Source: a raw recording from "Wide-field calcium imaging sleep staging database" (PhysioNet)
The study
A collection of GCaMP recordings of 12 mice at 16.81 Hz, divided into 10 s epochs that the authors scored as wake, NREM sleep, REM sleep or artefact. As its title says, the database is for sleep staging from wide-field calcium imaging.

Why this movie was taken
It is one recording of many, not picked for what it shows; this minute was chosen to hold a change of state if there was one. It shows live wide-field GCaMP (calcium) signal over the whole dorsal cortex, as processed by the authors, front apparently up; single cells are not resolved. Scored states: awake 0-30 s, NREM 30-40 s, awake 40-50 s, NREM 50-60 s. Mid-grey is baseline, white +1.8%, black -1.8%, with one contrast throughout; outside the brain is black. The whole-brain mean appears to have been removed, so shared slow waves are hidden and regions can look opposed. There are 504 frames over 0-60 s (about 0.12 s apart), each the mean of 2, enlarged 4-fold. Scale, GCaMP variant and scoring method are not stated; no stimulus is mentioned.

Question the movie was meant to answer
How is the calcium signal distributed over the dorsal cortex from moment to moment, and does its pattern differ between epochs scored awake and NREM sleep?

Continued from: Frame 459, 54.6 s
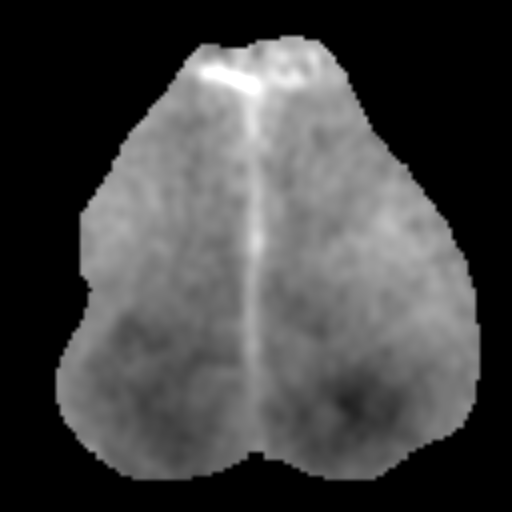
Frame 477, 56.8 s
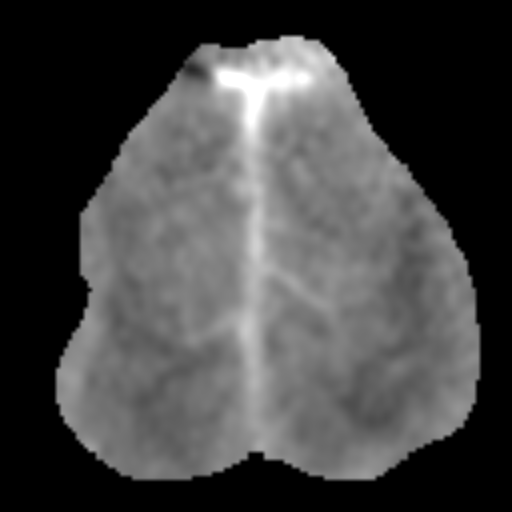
Low activity spreads forward along the lateral cortex on both sides of the NREM-scored animal as the visual dips ease from about 55 s. In the hemisphere with the deeper dip, lateral cortex gives up its excess in order from back to front: it passes below average at 55.2 s next to visual cortex, at 55.7 s in probable lateral somatosensory cortex and at 56.4 s farther forward, leaving a low band deepest at 56.1-56.7 s. The opposite hemisphere repeats the order between 55.1 and 56.5 s but dips only weakly. A paired sequence lasting about a second suits a low-activity phase travelling through cortical connections, or shared drive withdrawn from neighbouring areas in turn; the frames cannot separate these. In other work propagating slow waves are a hallmark of NREM but also occur in resting wake [PMC5401891]; the reach at 45 s in wake was shorter, stopping in lateral posterior cortex.

Paired side veins emerge from 55.0-55.3 s and are clear by 56.1 s, consistent with a hidden whole-cortex fall or lower blood absorption. The anterior deficit peaks at 55.7 s and shrinks while the lateral dip persists, so movement alone explains it poorly.

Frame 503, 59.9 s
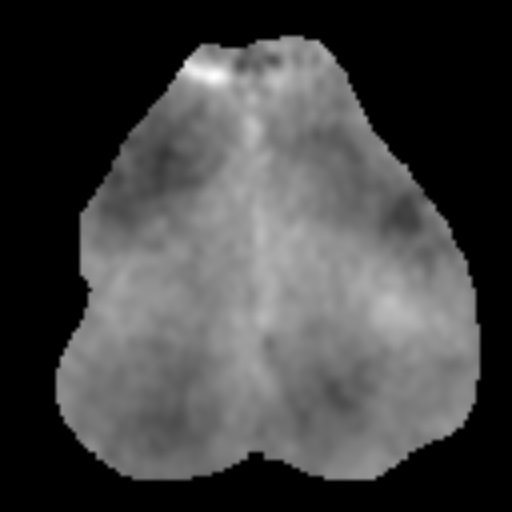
Frontal and anterolateral cortex, probably motor and neighbouring face or mouth somatosensory areas, loses activity relative to the rest late in the NREM epoch. The lateral band largely recovers by 57.9 s and gives way to a relative excess by 58.3 s, while visual cortex stays low in one hemisphere and, by 59.4 s, shows a weaker, more medial dip in the other. Frontal dips begin around 58.3-58.8 s and deepen through 59.9 s, to about -0.7% and -0.6%, broad in one hemisphere and more focal in the other. This paired, graded fall suggests waning shared thalamic or callosal drive, though blood absorption could contribute.

The anterior edge is already raised before the frontal dips begin and does not switch as they deepen, so movement alone explains them poorly. The midline and side veins fade by 58.8 s, perhaps as a hidden whole-cortex fall ends or blood volume recovers.

This is the minute's strongest frontal deficit, but weaker paired frontal dips of 0.3-0.4% occurred at 15-16 s in wake and at 34-35 s in NREM, so it is a stronger member of a recurring pattern rather than a NREM signature; the visual and lateral patterns also recur in both scored states.

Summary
In dorsal cortex, neuronal firing lets in calcium, and GCaMP reports the pooled result. Callosal axons and shared thalamic or arousal inputs probably explain why matching areas in the two hemispheres often changed together, though unequally.

In the first wake epochs, paired somatosensory dips recurred, deepest at 5.5 and 8.7 s. Visual and then lateral areas built up over about two seconds to a peak at 10.6-11.7 s and ran down over the next two. Parietal areas stayed low from about 17 s. Visual areas fell by 19.8 s and again by 25.5 s, and this posterior deficit carried across the boundary into NREM at 30 s.

In NREM, a lateral somatosensory dip at 33.2-34 s gave way to the minute's deepest visual dips and highest lateral signal at 37 s. Visual dips returned in wake at 44.4-46.8 s and in NREM from 53.8 s. Low activity then moved forward along lateral cortex on both sides (55.2-56.5 s), and frontal areas dipped by 59.9 s. Blood and movement probably shaped the veins, midline and anterior edge.

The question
Partly. The movie shows clearly how relative calcium is distributed: broad, often mirror-paired regions trade excess and deficit over about half a second to several seconds. It does not show a pattern that separates wake from NREM. The low-visual, high-lateral map is nearly the same at 37 and 54.6 s in NREM and at 45.1 s in wake. It is strongest in NREM here (a gap of about 2.2%, against 1.2% at 45.1 s), but another recording of this mouse reaches larger gaps in epochs scored awake, and paired frontal dips like that of 59.9 s as well. Regional fluctuations faster than 0.5 Hz were no larger in the NREM epochs, and no switch is visible at 30, 40 or 50 s. Mean removal hides the shared slow waves most likely to distinguish NREM, and these epochs are few and short, so the states may still differ.

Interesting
1. Visual cortex dips more deeply in one hemisphere than the other, at 25.5, 37 and 45.1 s, although both sides rise equally at 10.7 s. Uneven GCaMP expression or blood absorption should favour the same side always, but in two other recordings of this mouse the larger swings are on opposite sides. A local difference in drive that changes between sessions is therefore likelier, with low confidence. Retinotopic mapping with haemodynamic correction would test this.

2. Low activity passes from visual into lateral cortex, back to front, on both sides within about a second at 55.2-56.5 s in NREM. A shorter reach at 45.1 s in wake stops in lateral posterior cortex. It could be a travelling low-activity phase, perhaps local sleep in the wake case, or separate areas losing drive in turn. The order is clear; the cause is not. Lag maps from data keeping the mean, with local electrodes, could separate these.

3. At 10.6 s the midline and anterior edge collapse within 0.12 s and most of the remaining cortex steps up together by about 0.2%, on top of the slower visual and lateral build-up. The step is probably an offset created by mean removal around a movement or sinus change, while the build-up before it may be a brief arousal engaging cortex. The first reading is fairly likely, the second a guess. Body video, EMG, pupil and a calcium-independent reference channel would test both.

